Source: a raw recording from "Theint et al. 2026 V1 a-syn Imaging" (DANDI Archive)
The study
Lewy body dementias involve alpha-synuclein aggregates in cortical neurons and impaired visual perception. The authors injected primary visual cortex (V1) of Thy1-jRGECO1a mice with alpha-synuclein pre-formed fibrils, which seed aggregates, or a control solution, and imaged the awake mice through a cranial window over the following months.

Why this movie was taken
It is one of many recordings made to compare spontaneous and visually evoked activity. Mouse 967, awake and head-fixed, faces a black screen 1 month after injection; the file does not say which injection it got. No stimulus is given. Two-photon imaging of upper-layer V1; jRGECO1a brightens in neurons and their processes when they fire, and does not report aggregates. Left: fluorescence. Right: the same field as dF/F, the rise above each pixel's 30th percentile in this clip, 0% black to +78% white; its faint flickering grain is photon noise. Pixels are 1.1 µm, each panel about 0.41 mm wide. The 150 frames, 0.4 s apart (0 to 59.6 s), each average four raw frames, so fast events are blurred; this is about one fifth of the recording. Frames were aligned sideways, but motion in depth remains and bleaching is uncorrected.

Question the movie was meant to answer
Which neurons are active without visual stimulation, how often, and are they active separately or together?

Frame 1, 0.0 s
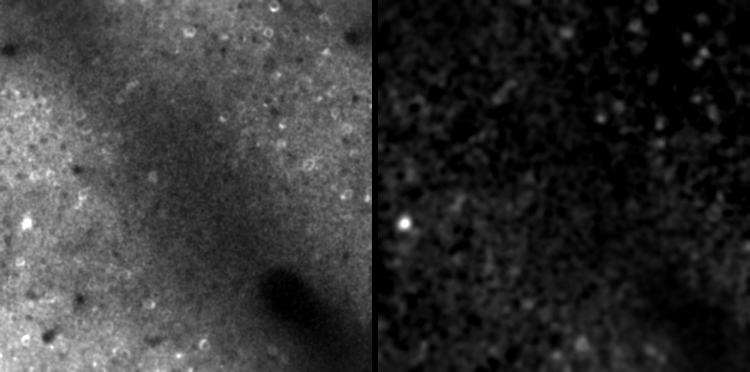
Upper-layer V1 here is a mesh of excitatory neurons whose dendrites and axons fill the space between cell bodies. Each action potential opens voltage-gated calcium channels, and jRGECO1a brightens as it binds the calcium, then dims as pumps clear it. In V1 of Thy1-jRGECO1a mice the signal halves in about 0.11-0.18 s (PMC6181368), so a single response can be mostly gone one frame later. Many labelled somata appear as rings because the sensor is largely kept out of the nucleus, while the diffuse glow between them is neuropil. The broad dark diagonal band is probably the shadow of a surface vessel, so neurons beneath it are under-reported; small dark holes are probably unlabelled cells or capillaries cut across.

With only a black screen, firing should arise mainly from recurrent cortical input, thalamic drive and the animal's arousal or movement. The recording asks which cells fire, how often, and whether they fire together; alpha-synuclein seeding could alter that balance, but this mouse's injection is unknown.

At this moment activity is sparse. One neuron near the left edge stands about 40% above its own local baseline, so it is probably firing or has just fired. Fainter, scattered rises, several on the far side of the vessel shadow, may be weak somatic or process activity, though a slight depth shift could mimic them. Most neurons and the neuropil are near baseline, with no population-wide event.

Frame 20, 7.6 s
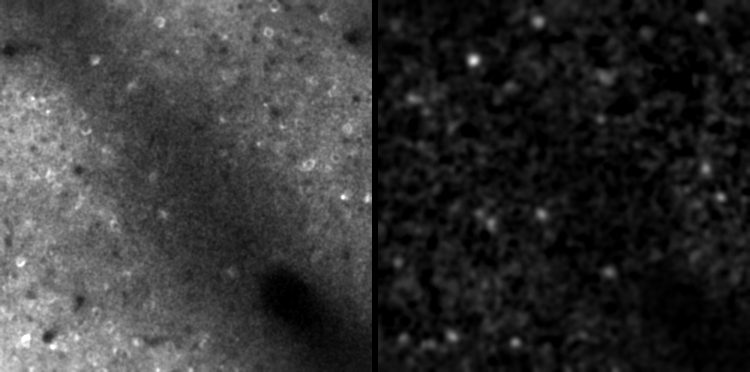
Spontaneous firing passes between changing small sets of neurons, with a partly synchronous burst in the middle. The left-edge neuron returned to baseline by 1.2 s, and at 2.4 s nearly the whole field was quiet. At 4.0 s the same neuron was active again, together with several cells farther along that edge and at least two distant ones. By 5.2 s it had faded, while a tight cluster of three neighbours stayed bright, one of them rising later than the others. Shared or recurrent input probably recruits such neighbours, though their spread-out timing suggests loose coupling.

At 5.6 s the whole field brightens by about 13% within 0.4 s, together with a neuron at the shadow's left margin. Shared input to the neuropil could do this, but tissue detail is soft at 5.2-5.6 s, so brain motion may contribute. A top neuron and one at the shadow's far edge, about 0.18 mm apart, then fire together from 6.0 to 6.8 s. Now a different, mostly weaker set is scattered across the field, including a few cells within the shadow, so neurons there are not wholly hidden. The accompanying rise in the neuropil is slight and comes without loss of sharpness, so weak shared activity is likelier than a depth shift.

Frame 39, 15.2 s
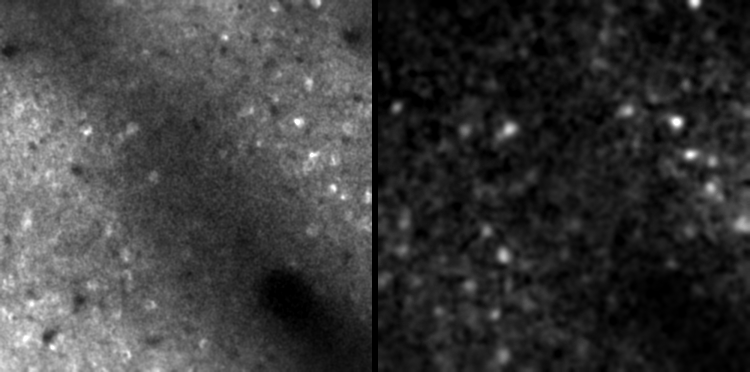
Two distant neurons, one at the shadow's left margin and one beyond it, about 0.23 mm apart, fire together three times with quieter gaps between. Both are raised from 8.4 to 10.0 s, again at 11.6-12.0 s, and again at 13.6-14.0 s. The left one stays high throughout the first bout, far longer than one transient, so it probably keeps firing; it restarts at 11.2 s, slightly before its partner. Shared long-range or arousal-related input would explain three matched bouts better than chance, though the two cells differ in strength each time. A third cell near the lower left joins only the first bout, from 8.4 to 9.6 s.

Between these moments most of the field is quiet at 11.2 s, apart from the restarting left neuron, and two adjacent neurons near the left edge rise together at 12.8 s. By 15.2 s, activity has spread to a loose group beyond the shadow, with the right neuron bright again and the left one weak, while a neighbour of the left neuron reaches its peak. The neuropil rises about 5% with them, and the tissue is as sharp as before, so shared activity is more likely than a depth shift. Somatic firing remains sparse.

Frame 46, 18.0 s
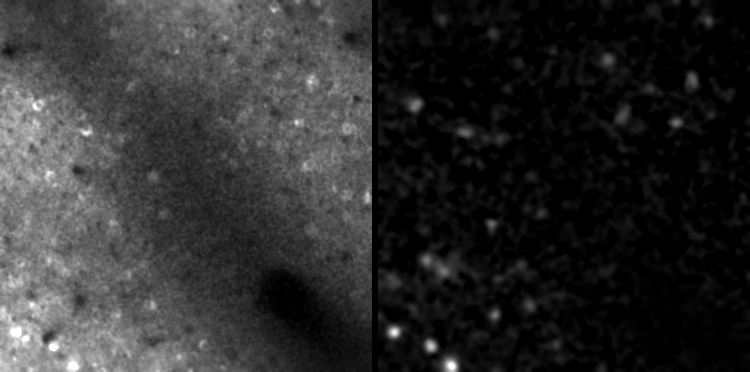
Activity moves on to new small groups, ending with a local, partly synchronous burst. Beyond the vessel shadow, the loose group seen at 15.2 s breaks up cell by cell: some members fade by 15.6 s, while one neuron stays bright through 16.0 s. The distant pair at the left margin and beyond the shadow is raised together again at 15.6-16.0 s. Two other neurons, one at the shadow's edge and one near the right edge, then rise by 16.8 s and peak together at 17.2 s. Both lose about three-quarters of their signal by 17.6 s, which two or three sensor half-lives can account for.

At 17.6 s about twenty somata stand out as the whole neuropil lies some 11% above baseline. The distant pair is among them, even when each cell is compared with its own surroundings, so this coincidence is not just the shared background. Arousal-related or long-range input could raise cells and neuropil together.

In the lower-left corner, two neurons brighten at 17.6 s and a third is bright with them at 18.0 s, within about 80 µm, while most of the field falls quiet. Shared local input or recurrent excitation probably recruits them; even at 17.6 s most labelled cells did not join.

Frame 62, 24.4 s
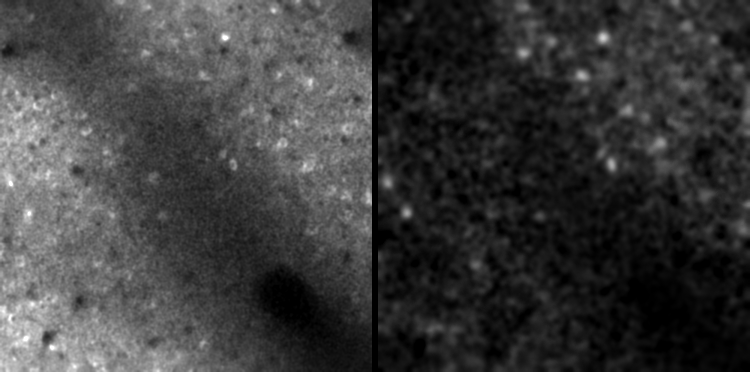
Spontaneous firing moves from isolated neurons to loose groups, ending with a regional rise beyond the vessel shadow. The lower-left trio is back near baseline by 18.8 s, as expected after a brief burst. In the otherwise quiet field, a top neuron fires strongly at 18.8 s and one at the shadow's far edge peaks at 19.2 s while the first is still bright. These are the two neurons that fired together at 6.0-6.8 s, so they may share input. The edge cell declines slowly through 20.4 s, probably with further spikes, and is bright again at 24.4 s with other cells.

At 21.2 s small groups brighten on both sides of the shadow, and the distant pair at the left margin and beyond the shadow is again raised in both members. Most then fade, but one left neuron dims, brightens again at 22.4 s and is weaker at 23.2 s, suggesting renewed spikes.

By 24.4 s several neurons beyond the shadow rise together over a diffuse glow. The neuropil there is 13-18% above baseline, against 6-8% in the lower left, and tissue detail is as sharp as before. Regional synaptic input driving both somata and neuropil is therefore likelier than movement, though most cells still do not join.

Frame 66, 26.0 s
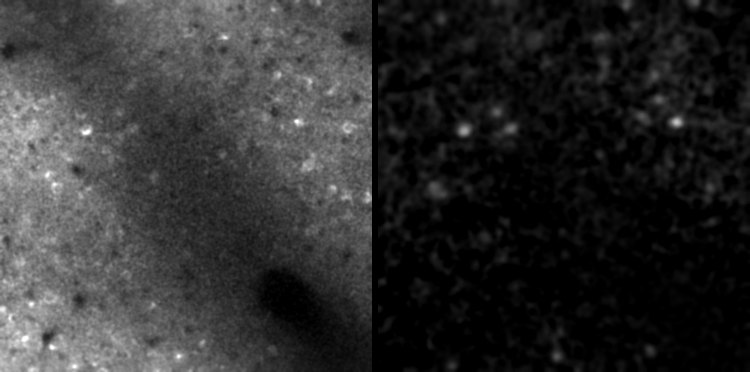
V1 has one of its broadest partly synchronous episodes so far, then falls back to a few cells. At 24.8 s about twenty neurons stand out on both sides of the vessel shadow, including one strongly at its left margin, one near the right edge and three neighbours between that cell and the shadow. Shared cortical or arousal-related input probably aligns them, but most neurons still do not take part.

The right-edge neuron stays bright at 25.2 s and fades by 26.0 s, as expected for a burst followed by calcium clearance. The left-margin neuron and one of the three neighbours instead dip at 25.2 s and brighten again by 26.0 s, suggesting renewed spiking, while the lower half is almost silent. They are the same distant pair seen earlier, and rising, dipping and recovering together strengthens the case for shared input.

The shadow-edge cell falls back to baseline between 24.4 and 24.8 s. One frame covers two to four half-lives of the sensor in this mouse line, and this soma is barely brighter than its surroundings when quiet, so clearance alone can make it seem to vanish. The surrounding tissue keeps its sharpness, so its firing with the group at 24.4 s was probably real.

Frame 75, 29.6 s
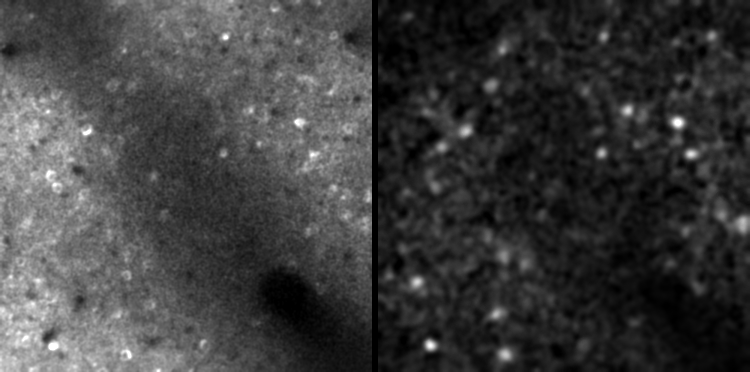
V1 empties its active set and recruits another, ending in its broadest coactivity so far. At 26.4 s a string of neurons beyond the vessel shadow rises together; by 27.2 s most have faded, while the top member has grown brighter, probably through continued spiking. At 28.0 s the lower half is nearly silent. The top neuron has faded by then but fires strongly again at 28.8 s.

The neuropil is about 8-11% above baseline from 28.4 s, and by 29.2-29.6 s about two dozen scattered neurons are active on both sides of the shadow. Two close neighbours beyond it, both raised at 26.4 s and weak in between, are the strongest pair there. One of them is also the partner of the left-margin neuron, which is again active with it at 29.6 s, so these cells probably share input.

One lower-left neuron rises at 26.4, 28.4 and 29.6 s and nearly vanishes at 28.8 s. The tissue around it is sharp at the first two rises and at the dip, so repeated brief bursts fit best. The lower left does soften at 29.2-29.6 s, so its last rise is less secure. Most neurons still do not join.

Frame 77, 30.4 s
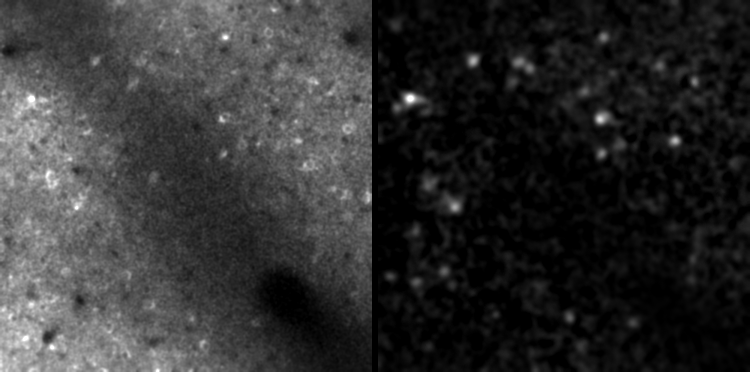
V1 turns over its active set within 0.4 to 0.8 s as the neuropil falls from 11% to about 3% above baseline. By 30.0 s the two close neighbours beyond the vessel shadow, the lower-left neuron and a left-margin cell have all dropped back together. Their bodies return to the faint rings or near-invisible profiles they have when quiet, and the tissue beyond the shadow stays sharp. Since this sensor can lose most of its signal in 0.4 s, a shared burst that has ended explains this without a loss of focus.

New neurons replace them. An upper-left neuron and one within the upper part of the shadow rise together at 30.0 s and stay bright at 30.4 s. Another beyond the shadow, beside the two neighbours, fires strongly at 30.0 s and is weaker at 30.4 s, as is a left neuron. A cell near the shadow's far edge brightens as its neighbour just below, active since 29.6 s, dims. This opposite change fits new spiking in one and calcium clearance in the other. The lower half falls quiet, and firing shifts between cells rather than spreading through the population.

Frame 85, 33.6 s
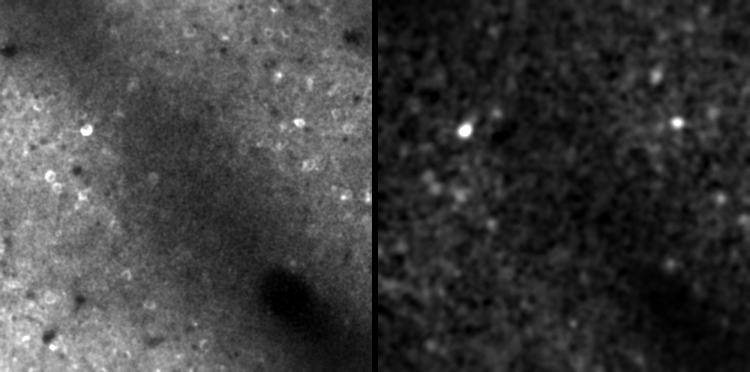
V1 falls into its quietest stretch so far, then two distant neurons fire strongly within a field-wide rise. At 30.8 s the upper-left neuron stays bright and one in the upper part of the shadow brightens further while most others dim, so these two probably keep spiking; the same two were active together at 7.6-8.0 s. Both have largely faded by 31.6 s, when a neuron beyond the shadow peaks. A left neuron, weak at 30.8 s, is bright again then, and at 32.0 s it shows a short extension that may be a dendrite.

At 32.4-32.8 s the field lies about 12% below baseline. Even measured against their own surroundings only four or five neurons stay active, and tissue detail is not blurred, so firing probably did fall. The drop is nearly the same everywhere, so a change in illumination could add to it.

At 33.6 s the neuropil jumps by about 15% in 0.4 s with no change in sharpness. One neuron at the shadow's left margin and another about 0.23 mm away, across the shadow, stand far above it. They are the pair that fired together at 8.8, 11.6-12.0, 14.0, 24.8 and 29.6 s. Such repetition favours shared input, perhaps arousal-related, over chance, and the neuropil rise is probably a population-scale synaptic event.

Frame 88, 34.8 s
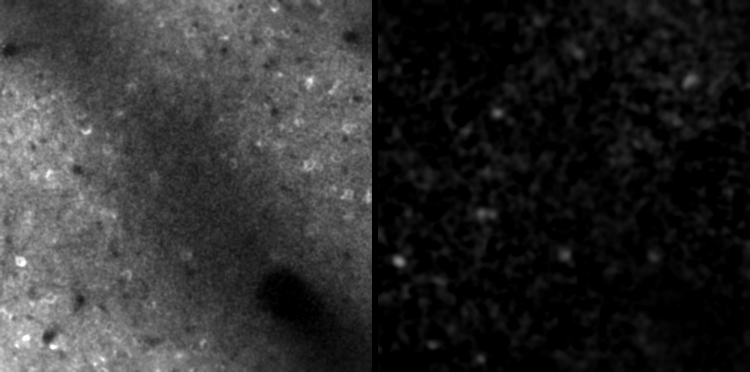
V1's field-wide rise subsides towards another lull, leaving only a few neurons active. The neuropil fades steadily, from about 11% above baseline at 33.6 s to 8, 5 and 1% at successive 0.4 s steps. A sharp rise followed by a slower decay is what a shared burst of input should leave. The two distant neurons separate. The one beyond the vessel shadow drops by half at 34.0 s and is near baseline by 34.4 s, while the left-margin neuron dims, then holds steady to 34.4 s, suggesting further spikes. Any shared input at 33.6 s therefore did not give them matching activity afterward.

The left-margin neuron then loses about two-thirds of its signal within 0.4 s, back towards the bright crescent that is its resting profile. The tissue around it stays sharp, so calcium clearance after its last spikes is enough.

Against that fall, a lower-left-edge neuron appears at 34.4 s and remains bright at 34.8 s. A weaker cell within the shadow and one beyond it also stand out by then. With no change in focus around it, the lower-left-edge cell is probably firing, while the two weaker signals remain uncertain.

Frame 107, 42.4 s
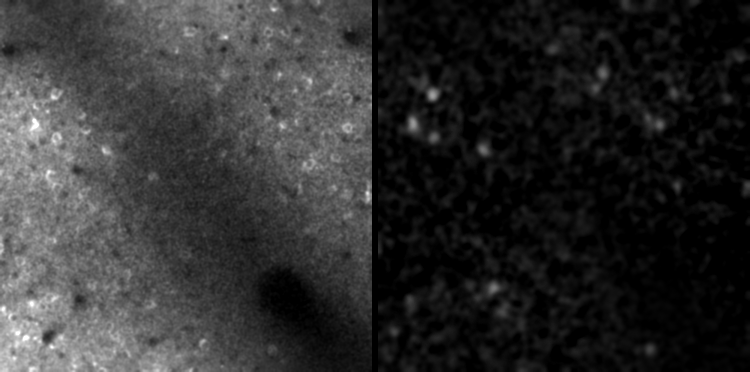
V1 passes through near-single-cell firing, a gradual shared rise and another quiet spell, then briefly recruits a small local group. One neuron near the lower end of the vessel shadow builds from 35.2 s to the strongest signal of its moment at 36.0 s, then decays over the next 0.8 s to silence, a complete burst with its rise and clearance both visible.

One neuron beyond the shadow is raised from 34.8 to 40.0 s, strongest at 37.2-37.6 s, and silent by 41.2 s. Repeated spiking must sustain it, since one transient would fade within a frame or two. At 38.4 s a different neuron near the right edge shows a short tail, possibly an active dendrite.

The neuropil climbs gradually from about 6% below baseline at 38.8 s to 8% above at 40.8 s. Two other right-edge neurons brighten at 40.0 s on that slope; such a slow climb suits drifting arousal or cortical drive, although optical drift is possible. By 42.4 s four left-side neurons within about 85 µm are active for a single frame while much of the field is quiet; local shared input is plausible, but so is chance. The lower-left-edge neuron fades in steps from 35.2 to 36.8 s with its ring still visible and rises again at 37.2 s, which supports renewed firing.

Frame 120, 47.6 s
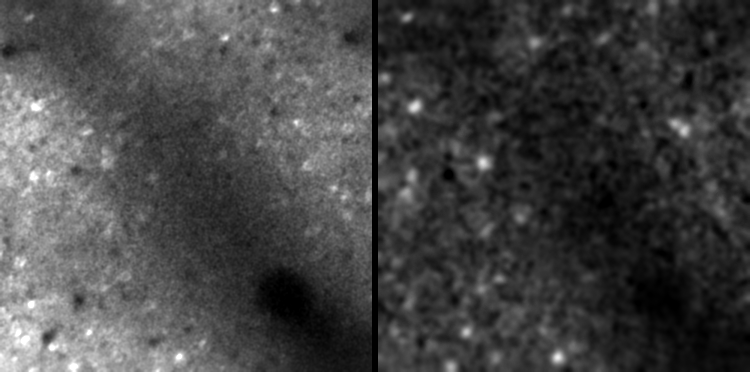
V1 loses the left-side group, falls into another lull, shallower than that at 32.4 s, then recruits a few strongly active neurons. By 43.2 s all four left-side cells are near baseline, so that local coactivity was brief. At 44.0 s the field is about 8% below baseline, and a top-edge neuron and two others beyond the vessel shadow stand out clearly. Somatic rings stay sharp and only about four cells are active, supporting a real drop in firing. The top-edge neuron is strong at 43.2-44.0 s, dims, and is strong again at 45.6-46.8 s, so it fires two prolonged bouts.

A lower-left neuron rises at 44.8 s and stays near its maximum to 46.0 s, dips at 46.4 s and recovers at 46.8 s, so it keeps spiking and restarts. At 46.8 s the left-margin neuron and its distant partner beyond the shadow fire together once more, beside a neighbour of the partner, with most cells between them quiet. Their repeated matching makes shared input more likely than chance.

The lower-left neuron fades through 47.2 s to baseline by 47.6 s, in steps that clearance can explain. The whole field then lies about 15% above baseline while rings blur, chiefly beyond the shadow. Depth motion probably makes many of the new spots there; shared neuropil activity may still supply the diffuse rise.

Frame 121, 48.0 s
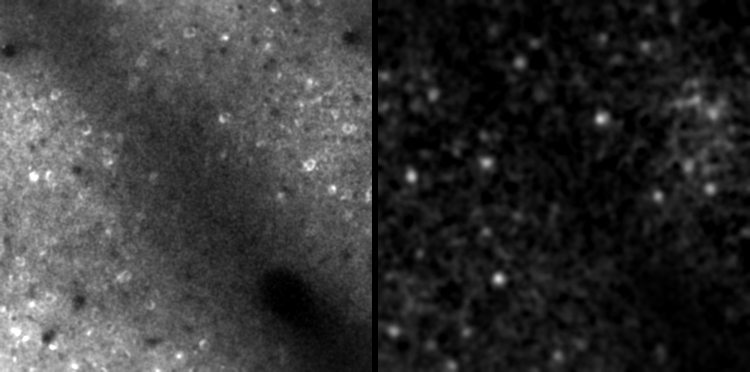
V1 drops from a field-wide rise of about 15% to one of about 6% within 0.4 s. This sensor can clear that fast, so the fall itself does not need motion. Ring-shaped somata nevertheless reappear on both sides of the vessel shadow, most clearly beyond it, so the tissue was briefly out of focus at 47.6 s. Several bright spots, including an upper-left neuron and a pair beyond the shadow, disappear as focus returns, so they are poor evidence of firing.

About twenty neurons rise above their surroundings, perhaps half a dozen of them clearly. A left-edge cell and one nearer the shadow are raised in both frames, so they are the likeliest to be truly active. One at the shadow's far edge and one in the lower left grow strong as rings return, so spiking and refocusing cannot be separated here. Near the right edge, a mottled glow persists over several cells, with neuropil about 12% above baseline there against 3-9% elsewhere, possibly local synaptic drive. One especially bright ring in this area rises about 20-40% above its own baseline, so it is probably firing, while another equally bright one stays near its baseline. High resting fluorescence therefore does not by itself mean firing.

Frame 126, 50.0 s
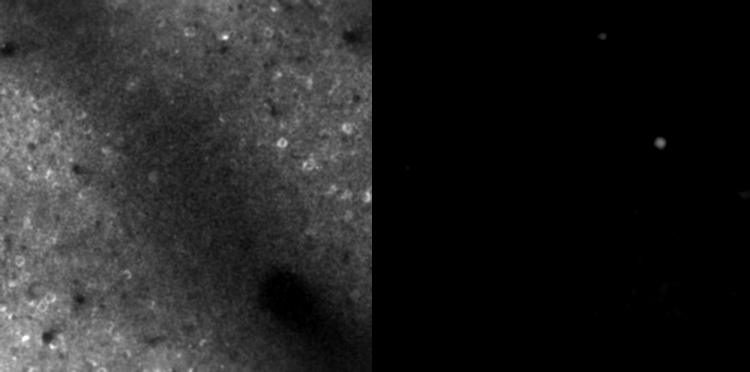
V1 winds down from scattered activity to near silence. The neuron at the vessel shadow's far edge fades stepwise from 48.0 to 49.6 s, more slowly than one transient would, so its rise at 48.0 s was probably real firing with a few later spikes. Near the right edge, the mottled glow shrinks to a few spots and the bright ring that rose at 48.0 s is back near baseline by 48.8 s; another neuron there peaks at 48.8 s and is gone by 49.6 s, fitting a brief burst as local neuropil drive faded.

By 50.0 s the whole field is some 13% below baseline, its lowest level so far. Many somatic rings remain visible and only about three cells stay active relative to their surroundings, so a real lull is likely, though uniform dimming of the field could exaggerate it. One neuron beyond the shadow stands out, with one near the top that began to rise at 49.6 s. The stronger cell also rose at 49.2 s but was near baseline at 49.6 s. Its body is hard to see when quiet and the tissue there is in focus at both times, so two separate bursts fit better than movement in and out of the focal plane.

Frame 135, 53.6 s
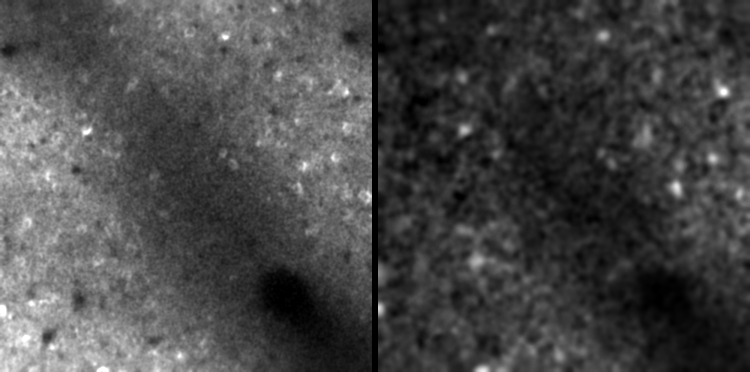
V1 comes out of its lull as small sets of neurons fire in turn, ending in the strongest field-wide rise of the recording so far. The neuron beyond the vessel shadow that stood out at 50.0 s brightens further at 50.4 s and is near baseline by 51.2 s, with its ring still faintly visible, as a real burst should leave it.

At 51.2 s two top neurons and four scattered along the left side are active together, then largely fade by 52.0 s. Several of their rings remain, so brief firing and calcium clearance explain this. A nearby top neuron instead stays raised from 49.6 to 53.6 s, with a slight maximum around 52.0-52.4 s, through repeated spikes. At 52.8-53.2 s a shadow-margin cell and another top neuron, about 0.18 mm apart, fire together. They are the pair that fired together at 6.0-6.8 and 18.8-19.2 s, so they probably share input.

Between 53.2 and 53.6 s the neuropil jumps by about 16%, unevenly, from 9% on the left to 25% in the lower right. The tissue blurs at 52.4 s, but by 53.6 s it is nearly as sharp as usual. A shared, perhaps arousal-related, volley is therefore likelier than brain motion, although a change in illumination could contribute.

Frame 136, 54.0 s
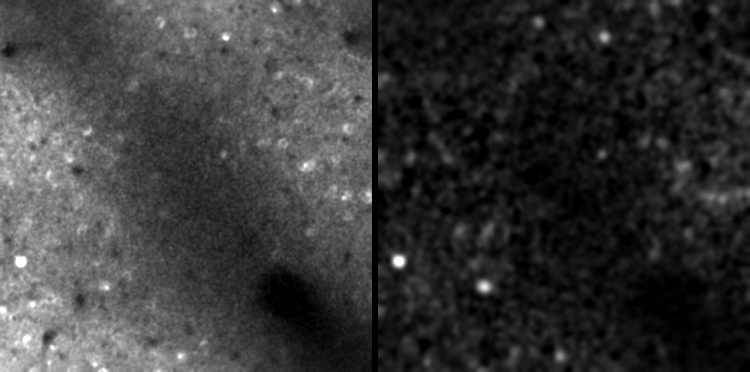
V1's field-wide rise halves within 0.4 s, from about 16% to 8% above baseline, leaving two lower-left neurons, about 0.1 mm apart, as its strongest signals. Calcium clearance in these neurons is fast enough for such a fall, so it fits the end of a shared volley. The cell nearer the left edge goes from indistinct to a filled, very bright soma while the surrounding neuropil falls, so a burst of spikes is likely. Its neighbour rises just as strongly in the same step, which could reflect shared local input; one coincidence may also be chance, and a small depth shift cannot be wholly excluded.

Beyond the vessel shadow, two of the strongest cells at 53.6 s lose their signal, and the nearby neuropil dims with them. The tissue there looks only slightly sharper than before, so most of this loss is probably calcium clearance rather than motion. A thin streak near the right edge is probably a neurite, either active or newly in focus. The top neuron raised since 49.6 s persists through the change, strengthening the case for repeated spiking.

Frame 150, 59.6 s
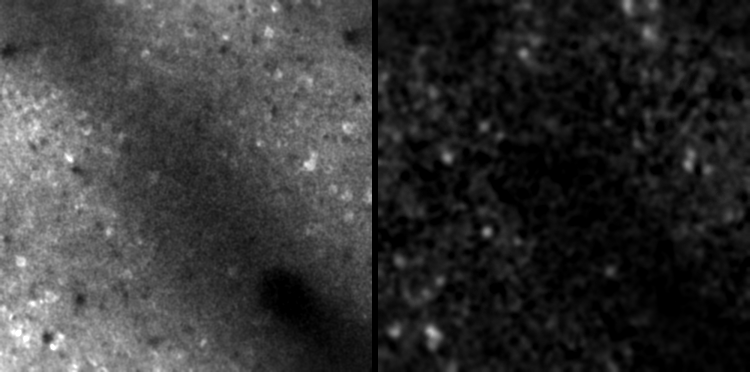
V1 ends the clip still sparse, with one neuron firing again. The two lower-left neurons bright at 54.0 s fade in steps through 54.4 s to near baseline by 54.8 s, in tissue that stays sharp, so ordinary clearance after a burst accounts for them. At 58.8 s the cell nearer the left edge is again a filled, bright soma, this time with a neuron at the shadow's upper far edge, about 0.27 mm away. Both are weaker by 59.2 s with their bodies still visible, fitting two brief bursts. Their coincidence could reflect shared input or chance.

In between, scattered neurons on both sides of the shadow rise at 56.0 s and mostly fade by 56.8 s. At 57.2-57.6 s tissue detail is blurred more than at almost any other time, so spots appearing then are poor evidence of firing. At 58.0 s the left-margin neuron fires strongly without its usual distant partner, so the two are coupled only loosely. The long-active top neuron is still raised at 58.0 s, then falls to baseline by 59.6 s with its soma in view, so its firing has stopped. A small lower-left group is newly raised at the end, but that corner has just softened, so it is uncertain.

Over this minute, neurons fired alone or in small, changing groups, while the neuropil rose and fell together across the field.

